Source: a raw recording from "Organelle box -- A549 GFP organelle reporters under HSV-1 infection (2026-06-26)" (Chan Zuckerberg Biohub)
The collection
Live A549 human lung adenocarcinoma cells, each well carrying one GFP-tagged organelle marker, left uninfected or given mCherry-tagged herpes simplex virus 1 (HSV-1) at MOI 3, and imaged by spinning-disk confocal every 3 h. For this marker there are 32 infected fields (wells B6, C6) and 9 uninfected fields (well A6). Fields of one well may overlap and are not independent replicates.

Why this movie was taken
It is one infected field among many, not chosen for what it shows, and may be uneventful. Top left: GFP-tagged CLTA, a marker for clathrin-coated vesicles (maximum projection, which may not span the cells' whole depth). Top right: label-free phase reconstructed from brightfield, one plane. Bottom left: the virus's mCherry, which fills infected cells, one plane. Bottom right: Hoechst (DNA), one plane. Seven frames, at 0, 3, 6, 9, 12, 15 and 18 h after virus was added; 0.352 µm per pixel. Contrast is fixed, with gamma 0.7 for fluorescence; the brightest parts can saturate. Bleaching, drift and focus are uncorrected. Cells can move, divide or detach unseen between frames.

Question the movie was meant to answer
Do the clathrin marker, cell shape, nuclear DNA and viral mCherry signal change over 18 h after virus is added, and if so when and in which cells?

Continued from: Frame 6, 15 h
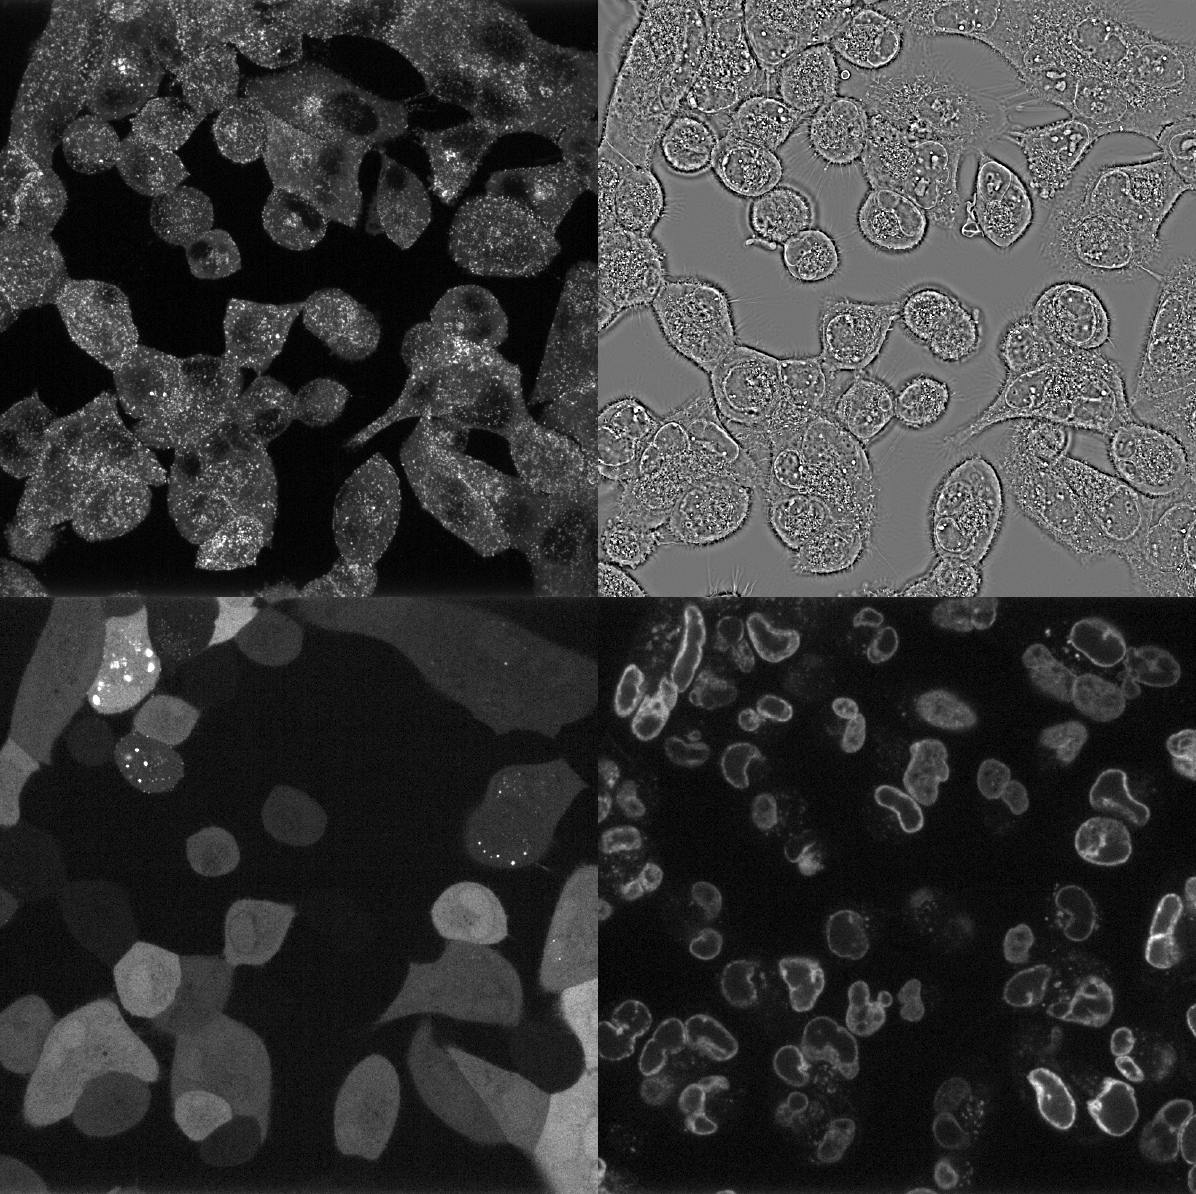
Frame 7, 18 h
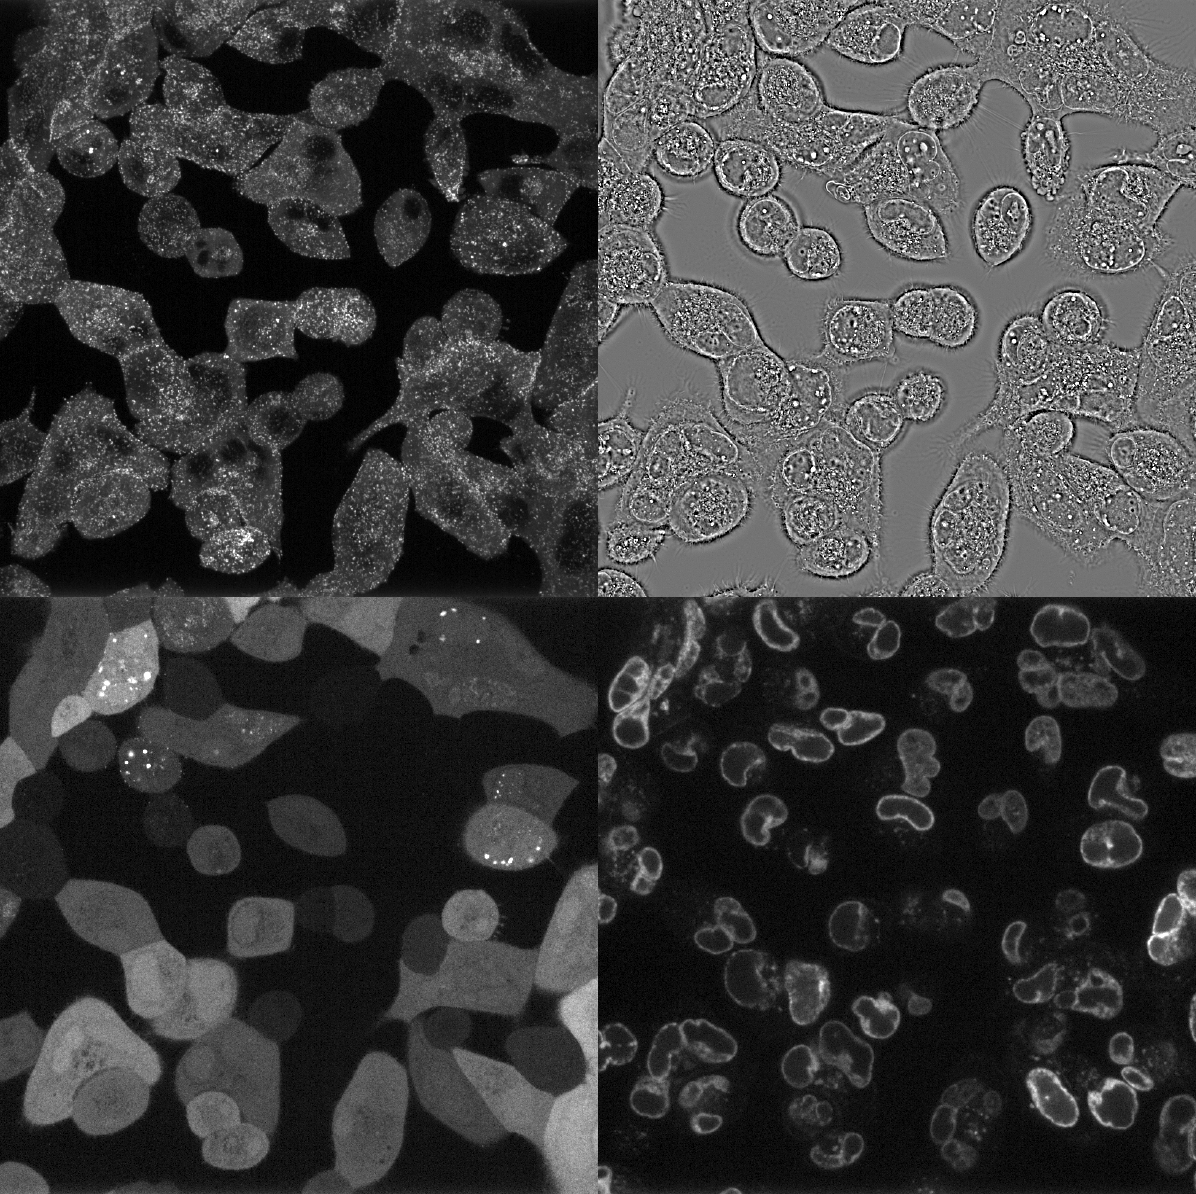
Viral expression now reaches almost every cell. Late cells are brightening, including the central rounded pair, whose two halves carry different mCherry levels, and many earlier positives are brighter still. About five cells, most in the upper centre, remain negative with Hoechst-filled nuclei, so they are uninfected, delayed or restricting the virus.

In many expressing cells mCherry outlines the nucleus, and where Hoechst is confined to a rim the nuclear interior is on average about 10% brighter than the adjacent cytoplasm. The reporter probably enters the space opened by displaced chromatin. Spots have spread to further cells and multiplied in the multinucleate upper-right one, which stays evenly filled with mCherry, as expected if its cells have fused; small mCherry-excluding holes there and at lower left are probably vacuoles.

CLTA puncta persist, but compact juxtanuclear clusters are down to less than half their starting density per cell area, supporting dispersal of trans-Golgi and endosomal membranes. One lower positive cell keeps a dense patch, and the upper cell of the right-hand pair keeps its cluster, so the effect is uneven. The lower cell of that pair has brightened past its neighbour, with a sharp border between them.

Retraction has levelled off rather than simply progressing: cell-free area stays near 26% of the field, one central rounded positive cell has lengthened into a spindle, and widespread lysis is not evident.

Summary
A549 cells use clathrin at coated pits and on trans-Golgi and endosomal membranes. HSV-1 uses the nucleus to replicate and, from other work, trans-Golgi membranes to envelop new particles (PMC3066548). At 0 h the sheet was nearly confluent, with scattered CLTA puncta and dense juxtanuclear clusters. At 3 h it stayed attached and silent for mCherry. By 6 h margins had retracted across much of the sheet, while only about four cells showed viral expression. Expression then spread out of step, from roughly eighteen cells at 9 h to thirty at 12 h, forty at 15 h and almost all by 18 h. Rim-bright nuclei began to appear at 6 h, and from 9 h many expressing nuclei changed from Hoechst-filled to hollow, probably as replication compartments displaced host chromatin, a process described in other HSV-1-infected cells (PMC6832731). Cells rounded and the sheet broke into islands; cell-free area rose from 1% at 6 h to 23% at 12 h, then levelled near 26%. Neighbours at the upper right probably fused between 12 and 15 h. CLTA puncta persisted, but compact clusters halved in density by 12 h and fell further by 18 h, probably as trans-Golgi and endosomal membranes dispersed. Widespread lysis was not evident.

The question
The movie largely answers yes, and other fields help assign the changes. Viral mCherry rises from about four cells at 6 h to almost every cell at 18 h. Nuclear DNA changes from 6 h and clearly from 9 h: rims and crescents occur mainly in expressing cells, several mCherry-negative cells keep filled nuclei through 18 h, and three uninfected fields show almost none. Cell shape changes by 6 h, in negative cells too. The uninfected sheets started less confluent but spread and closed their gaps, while two other infected fields, one from a second well, retracted on the same schedule; retraction therefore goes with virus addition, though not with each cell's own mCherry. CLTA loses compact clusters unevenly from 9-12 h in all three infected fields and not in the uninfected ones; rounding and projection still exaggerate this. Infected-cell Golgi fragmentation is known from other work (PMC5572415). The uninfected fields come from one well, and 3 h gaps limit timing and tracking.

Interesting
1. Cell retraction at 6 h precedes widespread mCherry, and several nuclei are rim-bright at 6 h or hollow at 9 h with little or none. The reporter may lag viral activity, or retraction may be a response to the inoculum or a signal from neighbours. I am confident of the order and that untreated cells do not do it, not of the cause. Compare UV-inactivated virus, mock inoculum and ICP4 staining.

2. mCherry spots do not simply follow expression. A dim cell already has them at 9 h, while some very bright cells lack them at 18 h. Lysosomal capture, possibly of neighbours' debris, seems as plausible as aggregation; confidence is moderate. Test with LAMP1 staining, and by mixing infected cells with labelled uninfected cells.

3. Hollow nuclei hold slightly more mCherry than the adjacent cytoplasm, about 6-11% on average from 12 to 18 h. Displaced chromatin may open accessible volume, or the reporter may be retained there; greater nuclear thickness is another possibility. Confidence is moderate. Test with z-stacks, ICP8 staining, photobleaching recovery and a viral DNA polymerase inhibitor.

4. The upper-right cells lose their border and share mCherry between 12 and 15 h, and another infected well builds a large cell with many gathered nuclei. Virus-driven fusion is likely; overlap of flat cells is the main alternative. Test with a membrane label and mixed two-colour cells.

